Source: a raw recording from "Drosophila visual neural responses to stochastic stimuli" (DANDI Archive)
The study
The authors image neurons of the motion-detection circuit in the optic lobe of living fruit flies by two-photon microscopy during visual stimulation. They alter ion channel expression in single cell types to ask how the timing of excitatory and inhibitory inputs relates to the speed tuning of the direction-selective T4 and T5 cells.

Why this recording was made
It is one of many in the collection, which includes control flies and flies with RNAi against the calcium channel cacophony in Mi4. This is a female control, no manipulation listed. Mi4 neurons, inhibitory medulla inputs to T4, carry GCaMP6f (brighter when calcium rises; excitation 930 nm). One grey fluorescence panel, 0 to 59.69 s, 195 frames, each averaging 4 raw frames (about 0.31 s at the stated 13 Hz; the series header says 3 Hz, taken as an error). It is an excerpt, raw frames 7121-7900 of 11369. The stimulus during the clip and its times are not stored, and scale is not recorded. Stored frames appear already motion-corrected, so black margins and jumps may occur; no bleaching correction was added. Smoothing is 1 px, contrast fixed, orientation possibly rotated or mirrored. Horizontal stripes or uniform flicker are probably stray stimulus light. The clip was not chosen for its content and may be uneventful.

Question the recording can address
Does Mi4 fluorescence change over this minute, and if so where, when and how synchronously across the field?

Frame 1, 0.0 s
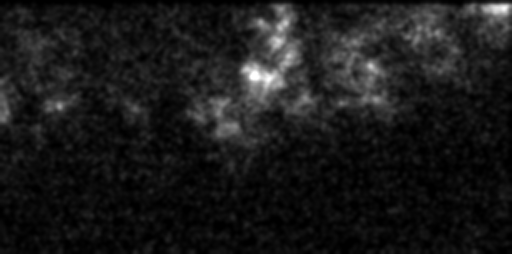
Mi4 neurons are columnar cells of the fly medulla, roughly one for each point in visual space. Other work shows that they are GABAergic, respond to brightening with a slow, sustained depolarisation, and deliver inhibition onto one side of the T4 dendrite in layer M10. That delayed, spatially offset inhibition is thought to help T4 reject motion in its non-preferred direction, so its timing should bear on T4's speed tuning. Mi4 probably signals largely by graded voltage: depolarisation opens calcium channels, including those built on cacophony, and calcium drives GABA release. GCaMP6f reports that calcium step, with its own kinetics adding to the delay. This unmanipulated female gives the normal behaviour against which cacophony knockdown can be compared.

Here the labelled neurites form separate clumps along an irregular band, probably arbors or terminals of neighbouring columns, while the tissue on one side of the band is almost dark, as expected where Mi4 has few processes. One central cluster is far brighter than the diffuse arbors beside it. It may hold more calcium, but more indicator, denser membrane or better focus would look the same. A single frame therefore gives no activity state; only changes over time, compared between clusters, can.

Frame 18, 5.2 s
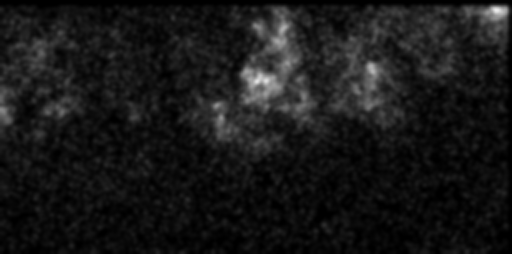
Mi4 calcium probably falls in several columns together at the end of these five seconds. The central core, its strand, the neighbouring arbor and the diffuse arbor near the far bright spot are all bright at 3.4 s, and by 5.2 s the core has lost about 30% of its signal, the strand over a third and the neighbouring arbor about a quarter. Arbors on the opposite side of the band are mixed: neurites flanking the core there fade too, but the most diffuse patch holds.

The weak signal in the unlabelled tissue, steady until now, begins to vary from about 4.6 s. That is probably stray stimulus light, so the fall may follow a change in what the fly sees. Mi4 follows brightness as a low-pass, non-adapting ON cell in other work (PMC7069908), so less light at a column's point in space, or surround inhibition, could lower its calcium.

The tissue also shifts slightly at 5.2 s, which probably exaggerates the last frame's dimming, especially in the diffuse arbor. One fall cannot yet be called a response.

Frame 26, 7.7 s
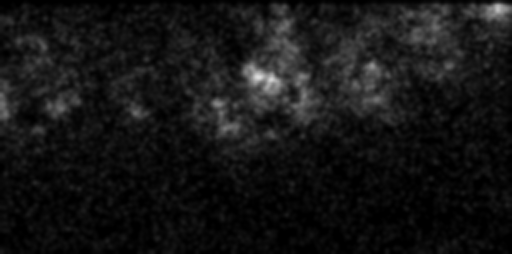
Mi4 calcium goes on falling in several arbors. The core drops steadily to about 70 to 75% of its average by 7.4 to 7.7 s, and the strand of neurites leading from it drops further, to about half. The neighbouring arbor also declines, to roughly three quarters. The diffuse arbor near the far bright spot has partly recovered from its very low 5.2 s, so that extreme was mostly the brief tissue shift, but it stays below its average at 7.7 s.

The fall now spans about three seconds and core and strand share it, as they would if they belong to one Mi4 terminal or to neighbouring columns receiving the same input. It continues while stray light still flickers in the unlabelled tissue, which fits reduced calcium entry during a visual stimulus. Two things argue against a loss of excitation or bleaching: the flanking neurites toward the neighbouring arbor dim little, and the nearer small clump brightens. Focus is not excluded, because thin neurites would suffer most from a small shift.

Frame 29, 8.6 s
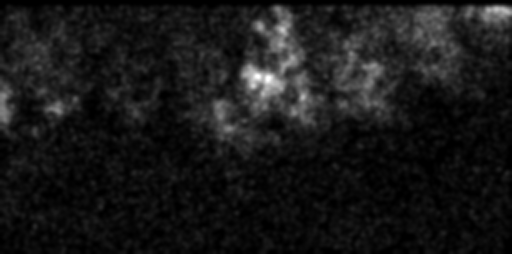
Mi4 arbors begin to recover together. From 7.7 to 8.6 s the core rises from about 73 to 95% of its average and the strand from about 51 to 85%, while the neighbouring arbor, the diffuse arbor near the far bright spot and the neurites flanking the core gain signal too. The rise is therefore shared by several columns. The exception is the nearer small clump, which fades slightly by 8.6 s.

A graded return of calcium entry would fit this speed and spread. It starts while stray light in the unlabelled tissue still flickers, so if that light marks a stimulus, Mi4 calcium is already recovering before the stimulus ends, through adaptation or because the scene itself has changed.

The strand resolves into a kinked, beaded process as it brightens. Steadier tissue may sharpen it, but brighter neurites also stand out better from photon noise, so this detail alone does not show a focus change. A rise that lasts would favour calcium.

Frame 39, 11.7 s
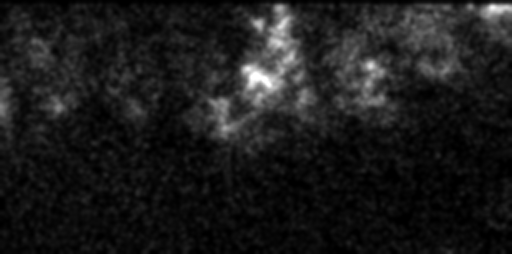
The central Mi4 cluster keeps its 8.6 s rise and builds on it. Its core stays near its average at 9.2 to 9.5 s and climbs to about 115% by 11.7 s, and the strand climbs to over 120%. The rise thus passes the persistence test, having now lasted three seconds.

Other columns join: the neighbouring arbor, the diffuse arbor near the far bright spot and the neurites flanking the core on the other side are all above average by 11.7 s. The stray-light flicker in the unlabelled tissue has stopped by about 9.8 s, and Mi4 signal is high again, much as it was before the flicker began. Sustained calcium entry under a steadier visual scene would fit a non-adapting cell.

The flanking neurites toward the neighbouring arbor do not follow and are fainter than at 8.6 s, so the rise is not simply more excitation light. At 11.7 s a thin process appears between the core and the small clump beside it, a one-off detail that could be a focus change.

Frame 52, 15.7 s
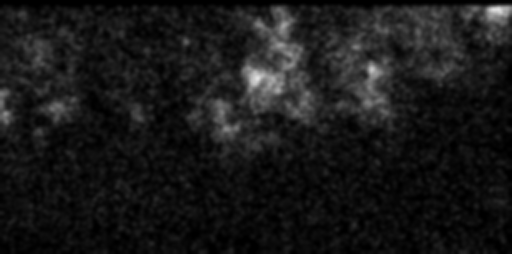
Mi4 arbors begin a second shared fall. The core stays bright to about 14.5 s and then drops, to about 80% of its average at 15.7 s. The strand peaks near 12.6 to 12.9 s, eases, and falls with it. The diffuse arbor near the far bright spot dims sharply at 15.7 s and the neurites flanking the core away from the neighbouring arbor less so, whereas the neighbouring arbor so far stays near its average.

Flicker of the unlabelled tissue returns at about 14.5 to 14.8 s, ten seconds after it first appeared, and the core again starts to fall with it. This repeat makes it likelier that calcium entry drops in several columns when a visual stimulus starts. Bleaching would not reverse and then recur on this schedule.

The image margin shifts at 15.7 s, so tissue movement may add to that frame's dimming. The fly could also move at each stimulus, so timing alone does not separate movement from calcium.

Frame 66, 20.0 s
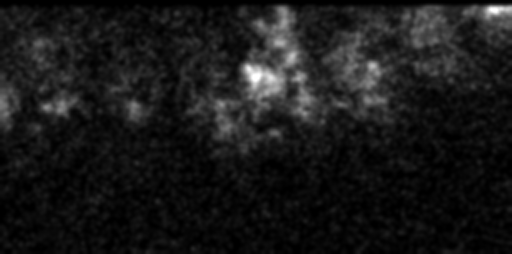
Mi4 arbors reach a second shared low and recover together. The core is lowest at about 17.2 to 17.8 s, near three quarters of its average, and the strand falls to about two thirds. The neighbouring arbor and the diffuse arbor near the far bright spot are also low around 17.2 s, and all four are back near average or above by 20.0 s. The core's brief brightening at 16.3 s interrupts the fall without ending it.

The low comes about three seconds after the stray-light flicker returned, as in the first cycle, and the recovery continues as the flicker stops at about 18.8 s. A recurring, synchronous drop in calcium entry across several columns is now the best reading.

Neurites flanking the core away from the neighbouring arbor recover late, from 19.4 s. The nearer small clump suddenly brightens to about one and a half times its average at 20.0 s, more than its frame-to-frame noise, so columns also have local histories.

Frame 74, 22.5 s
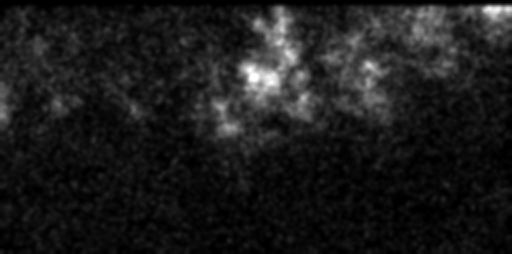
Most Mi4 arbors rise together toward another high. The core reaches about 120% of its average by 22.5 s, with the strand, the neighbouring arbor, the diffuse arbor near the far bright spot and the flanking neurites all around 115 to 125%. The unlabelled tissue shows no flicker, so this again looks like high, sustained Mi4 calcium while the scene is steady.

The two small clumps differ. The nearer one flares to about twice its average at 20.3 s, well above its noise, then eases and is still at or slightly above average at 22.5 s, while the farther one falls from about 130 to 75%. A local calcium event in one column could produce the brief flare, as could a neurite passing through focus, and a single event cannot separate these.

The core's second bright spot at 22.5 s sits within its usual outline, so it needs no change of plane; photon noise redraws such detail from frame to frame.

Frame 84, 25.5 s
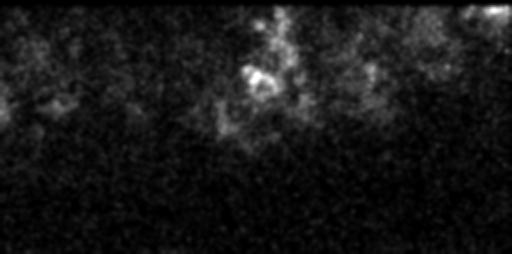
Mi4 calcium passes its high and begins a third shared fall. The core peaks at 23.4 s and holds to 24.0 s, at about 120% of its average, with the strand nearer 130 to 140%. From about 24.3 s core, strand, neighbouring arbor, diffuse arbor and flanking neurites all lose signal, unevenly, and by 25.5 s all are at or below average. The fall in several columns at once points to reduced calcium entry and not to one neuron's local history.

Flicker in the unlabelled tissue returns at about 24.6 s, again ten seconds after its previous start. A tissue shift at 24.6 s comes with it, so movement probably sharpens this onset, perhaps because the fly reacts to the stimulus.

The core's partial ring at 25.5 s is the clearest view so far of an arch within the terminal. It need not mean a new focal plane, since a dimmer core is less saturated and noise is large. The small clumps again differ, the farther one brightening by 24.6 s as the others fall.

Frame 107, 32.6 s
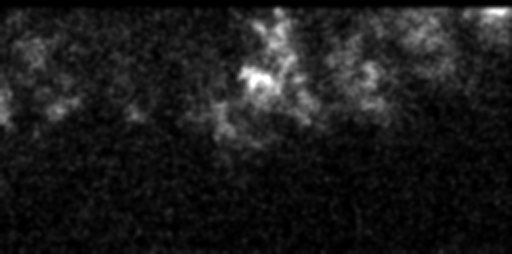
Several Mi4 arbors go through a third slow dip and recovery together. The core is at 75 to 85% of its average from 26.8 to 30.2 s and the strand is similarly low. The neighbouring arbor, after a brief return at 25.8 to 26.2 s, falls to about 75% near 27.1 s, as do the diffuse arbor near the far bright spot and the neurites flanking the core on the other side. These three recover by about 29.5 to 30.2 s, a little ahead of core and strand, and all are at or above average by 31.4 s.

The stray-light flicker lasts until about 29.5 s, so the low again falls within it and the high follows it. A third repeat makes a stimulus-linked drop in calcium entry across columns likely. Flanking neurites toward the neighbouring arbor stay close to average through the dip, which argues against a loss of excitation.

The image margins jump at 28.9 s, after the arbors are already dim, so that jump cannot have started the fall. The staggered recovery may reflect different points in visual space.

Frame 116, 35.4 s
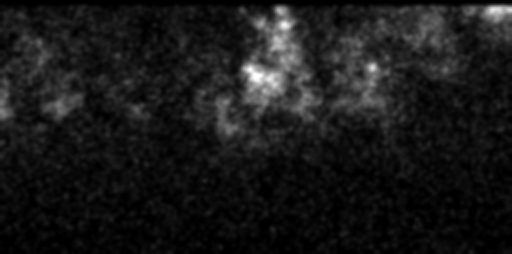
Mi4 calcium stays high in several columns and then starts to ease. The core remains at or above its average throughout, reaching about 115% by 34.8 s, and the strand peaks with it at over 130%. The neighbouring arbor and the neurites flanking the core are also high at 34.8 s, while the diffuse arbor near the far bright spot peaked earlier, at about 32.9 s. This shared high has lasted over three seconds under a steady background, as expected if the cells follow the scene without adapting.

By 35.4 s the neighbouring arbor, the diffuse arbor and the neurites flanking the core away from it are lower again, just as flicker in the unlabelled tissue returns at about 34.5 to 35.1 s. The core has barely begun to fall.

The core's arch, paired spots and slanted ridge are small rearrangements at nearly constant brightness, so they are probably photon noise and slight movement. The nearer small clump is fainter than at 32.6 s and takes little part in the shared high.

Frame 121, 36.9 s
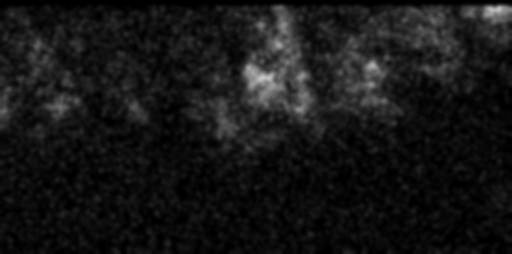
Mi4 arbors undergo a fourth shared fall. The core drops from just above its average at 35.4 s to about 80% by 36.3 s and stays there to 36.9 s, and the strand falls steadily to nearly 70%. The apparent recovery at 36.6 s is within frame-to-frame noise. The neurites flanking the core away from the neighbouring arbor reach about 70%, and the neighbouring arbor follows by 36.6 to 36.9 s, while the diffuse arbor near the far bright spot is already low.

The fall comes while the unlabelled tissue flickers, as in the three earlier cycles. A stimulus-linked loss of calcium entry in several Mi4 columns explains it better than bleaching, which could not recover between cycles. The flanking neurites toward the neighbouring arbor and the nearer small clump hold, so the excitation has not simply weakened.

At 36.0 s the strand resolves into a thin, curved process reaching the core. This suggests that strand and core are continuous, which would explain why they fall together.

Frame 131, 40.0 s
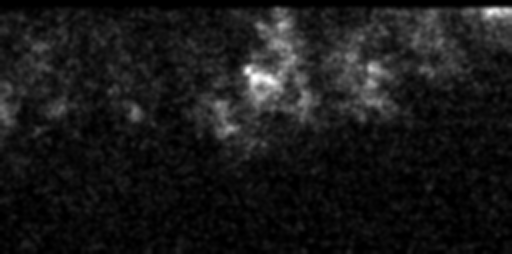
Mi4 calcium stays low in the central cluster for most of this interval. The core creeps from about 80% of its average at 37.2 s to about 90% by 38.8 s, hovers there, and only reaches average at 40.0 s, with the strand still a little lower. The neighbouring arbor and the neurites flanking the core away from it recover sooner, and both are at or above average by 40.0 s; the diffuse arbor near the far bright spot dips again at 39.4 s before rising.

The flicker of the unlabelled tissue continues to about 39.1 s, so this low again coincides with it. The slow, staggered recovery is expected if calcium entry returns column by column, or if each column's point in space sees the change at a slightly different time.

The core again shows an arch around a dimmer centre at 40.0 s, as at 25.5 and 31.4 s. This outline is probably real terminal structure, visible when noise allows. Both small clumps weaken around 39.4 s, and the nearer one then returns.

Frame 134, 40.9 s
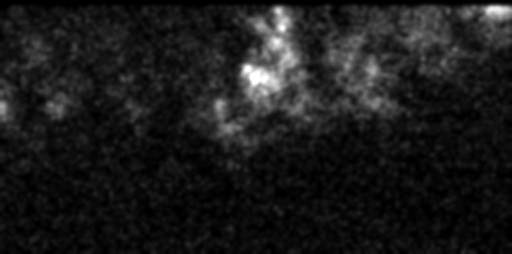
The central Mi4 cluster and its strand brighten together over about 0.6 to 0.9 s, completing the recovery from the fourth low. The core rises from about its average at 40.0 s to nearly 125% at 40.9 s, and the strand from about 90 to 135%. The rise comes one to two seconds after flicker in the unlabelled tissue stopped, so calcium entry probably returns as the scene becomes steady.

Other columns are already up: the neighbouring arbor stays near 110% of its average, although single beads within it dim, and the diffuse arbor near the far bright spot and the neurites on the core's other side are around or just above average. The central cluster is thus the last and steepest to join a shared recovery. The small clumps go opposite ways and are not part of it.

The core's arch gives way to a compact bright mass. Some of this comes from its brightest points approaching the top of the display range, which hides internal detail.

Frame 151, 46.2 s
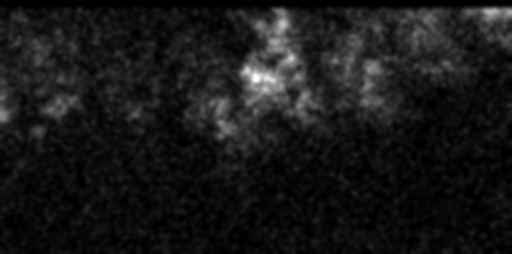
Mi4 calcium stays high for about four seconds and then falls in several columns together. The core remains at or above its average, mostly 110 to 130%, until 44.6 s, apart from brief noise near 43.1 s, and the strand stays near 125%. The neighbouring arbor, the diffuse arbor near the far bright spot and the flanking neurites are also high up to 44.6 s, so the rise seen at 40.9 s belonged to a shared high.

From 44.9 s core and strand fall to slightly below average by 46.2 s, and the neighbouring and diffuse arbors drop further, to nearly 85%. Flicker of the unlabelled tissue returns at about 45.2 to 45.5 s, ten seconds after the last onset, and the fall comes at nearly the same time. Calcium entry dropping across columns at each stimulus is the likeliest cause.

The cells keep their layout as they dim, and the small clumps do not fall with them, which argues against bleaching or weaker excitation.

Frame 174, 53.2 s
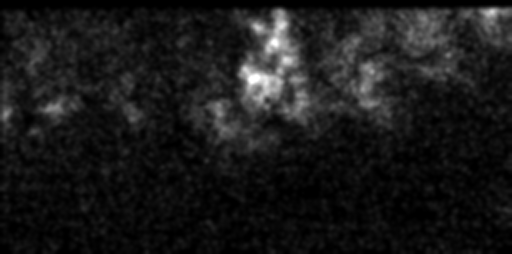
Mi4 arbors pass through a fifth low, shallower and less regular than the earlier ones, and recover together. The core is near its average at 46.5 to 47.7 s, rises briefly at 48.0 to 48.6 s, and is lowest at 49.5 s, at about 84%. The strand follows it, the neighbouring arbor stays at 75 to 95% from 46.2 to 49.8 s, and the diffuse arbor near the far bright spot is mostly low apart from one bright frame at 48.0 s. The unlabelled tissue flickers until about 49.2 s.

A tissue shift at about 49.5 s deepens that low point, and the small clumps dim with it, so part of the dip is movement.

From 50.8 s core, strand and diffuse arbor are at or above average, with the flicker gone, and the neighbouring arbor peaks at 51.1 s. The strand goes on rising to about 130% by 52.6 to 53.2 s while the core stays level; the core's brightest points are near the top of the display range, which may hide part of its rise. This return again fits calcium entry recovering in several columns.

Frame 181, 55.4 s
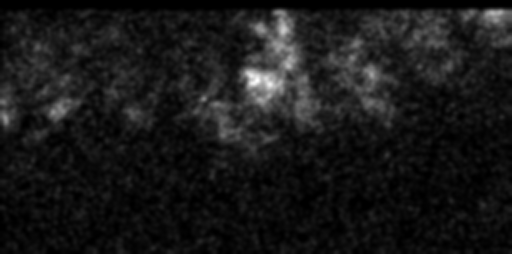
The central Mi4 core and its strand hold their high together and then fall together. The core stays at about 110 to 118% of its average to 55.1 s and the strand at about 115 to 125%, easing from its 53.2 s peak; both drop to about 97% at 55.4 s. They therefore behave as one process would, and the strand's recent rise needs no separate focus change to explain it.

The diffuse arbor near the far bright spot and the neighbouring arbor are lower too, from 55.1 s, at about 80 to 85%. The unlabelled tissue begins to flicker at about 54.5 to 54.8 s, ten seconds after the previous onset, so this looks like the start of a sixth shared drop in calcium entry.

The farther small clump stays bright, which argues against bleaching or weaker excitation. A tissue shift at 55.4 s probably adds to that frame's dimming, so the size of the fall must be judged from what follows.

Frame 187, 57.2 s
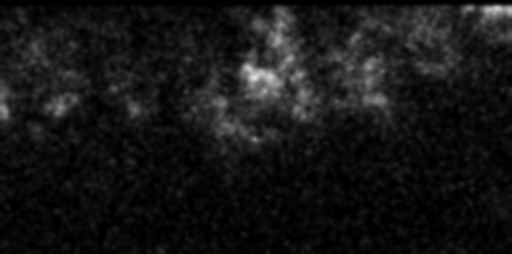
Mi4 calcium settles into a sixth shared low. The core stays just below its average from 55.7 to 56.9 s, clearly under its earlier 110 to 118%, and drops to about 84% at 57.2 s, so the dimming at 55.4 s was the start of a real decline. The strand falls to about 72%. The diffuse arbor near the far bright spot remains near 75 to 90%, and the neighbouring arbor is mostly below average apart from one frame at 56.9 s.

The unlabelled tissue flickers throughout, as in every earlier low, and the lowest point again comes about two and a half to three seconds after flicker began. Repeated, time-locked dimming of several arbors is hard to attribute to chance movement.

Both small clumps are at or above average and do not join in, so excitation and bleaching are unlikely causes. Flanking neurites toward the neighbouring arbor sharpen and blur, so small focus changes also occur.

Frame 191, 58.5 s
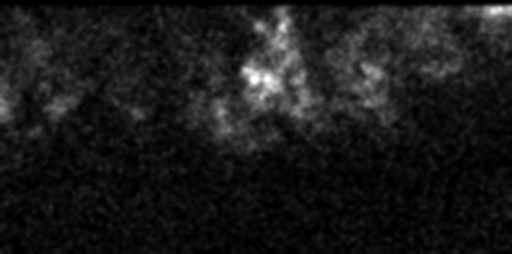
Mi4 arbors begin to recover together from the sixth low. The core rises from about 84% of its average at 57.2 s to about 106% at 58.5 s, and the strand from about 72 to 96%. The neighbouring arbor, the diffuse arbor near the far bright spot and the neurites on both sides of the core also gain signal, so the recovery is shared.

It starts while the unlabelled tissue still flickers, as after several earlier lows, which suggests that calcium entry begins to return before the presumed stimulus ends. That could reflect adaptation, or a stimulus that itself changes.

The core passes from a ridge to a peak to a pair of spots, but these stay within its usual outline and at this noise level need not mean a changed focal plane. The nearer small clump is bright at 57.8 s and weaker by 58.5 s, and the farther one changes little, so the small clumps again take no part.

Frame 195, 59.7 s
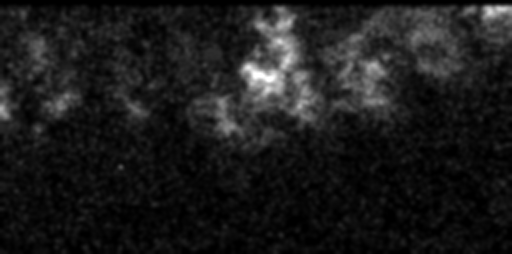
Several Mi4 arbors complete their recovery together. The core holds near 115% of its average and the strand near 110%, the neighbouring arbor and the diffuse arbor near the far bright spot, low at 59.1 s, rise to about 115% by 59.7 s, and the flanking neurites and the nearer small clump strengthen too. The flicker of the unlabelled tissue has stopped, as at each earlier recovery. The curved strand and the ring-like diffuse arbor are usual outlines seen more clearly, so steadier tissue may help but is not needed to explain the rise.

Over the minute the central cluster, the neighbouring arbor, the diffuse arbor and some flanking neurites dimmed and recovered six times, about every ten seconds, each time when the background began to flicker. Other neurites and the small clumps did not keep this rhythm. A shared, stimulus-linked fall and return of Mi4 calcium is the likeliest reading, although without stored stimulus times the link rests on stray light and remains an inference.

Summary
Mi4 neurons are columnar, GABAergic medulla cells (PMC5435463). In other work they follow brightness as low-pass, non-adapting ON cells and inhibit the null side of the T4 dendrite (PMC7069908), which helps oppose non-preferred motion. GCaMP6f reports the calcium step between voltage and GABA release.

Here several Mi4 arbors dimmed and recovered together six times, about every ten seconds. Lows in the core came at about 7.4, 17.8, 28, 37, 49.5 and 57.2 s, with highs between. On average the core lost about 21%, its strand 31%, the diffuse arbor near the far bright spot 22% and the neighbouring arbor 15%. Each fall began close to when the unlabelled tissue started to flicker, at about 4.6, 14.6, 24.6, 34.6, 45 and 54.6 s. The flicker lasted four to five seconds and is probably stray stimulus light. Recovery began before it ended. Flanking neurites toward the neighbouring arbor and the small clumps did not keep the rhythm, and the core was as bright in late highs as in early ones, so weaker excitation and bleaching are unlikely. The arbors' average layout was nearly the same in lows and highs, which argues against focus as the main cause. Small tissue shifts did occur, some at flicker onset.

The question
Yes. Mi4 fluorescence changes over seconds, with a period of about ten seconds, in the central core and strand, the neighbouring arbor, the diffuse arbor and the flanking neurites on the core's other side. These change largely in synchrony, with onsets and recoveries differing by up to a second or two. The fifth cycle is the weakest. Some neurites and the small clumps follow other courses; the nearer clump flared briefly at 20.3 s. Another control fly's recording shows the same ten-second rhythm and flicker, with a comparable drop, so the pattern is not peculiar to this clip. The likeliest reading is a visual response in which Mi4 calcium is lower during each stimulus period. Stimulus content and times are not stored, so this remains an inference, and a stimulus-locked movement of the fly could contribute.

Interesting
Mi4 signal falls, and does not rise, while the background flickers. The stimulus may be darker on average at these columns than a steady interval, or may drive surround inhibition. Confidence is moderate for the fall and low for the cause. Stored stimulus times, with local flashes and wide-field patterns shown separately, would test it.

Neighbouring neurites differ: those on one side of the core keep the rhythm and those on the other do not. They may view a part of space outside the stimulus, or belong to another region of the cell. Confidence is moderate that the difference is real. Receptive field mapping, with sparse labelling and a calcium-independent red marker, would tell.

The core shows an arch around a dimmer notch and the diffuse arbor a ring around a dim centre, both present in the average over the minute. I am fairly confident that both are real structure, perhaps neurites around unlabelled partners. For the ring a cell body with a dark nucleus is possible, as scale is unknown. A calibrated stack with nuclear and layer markers would distinguish these.

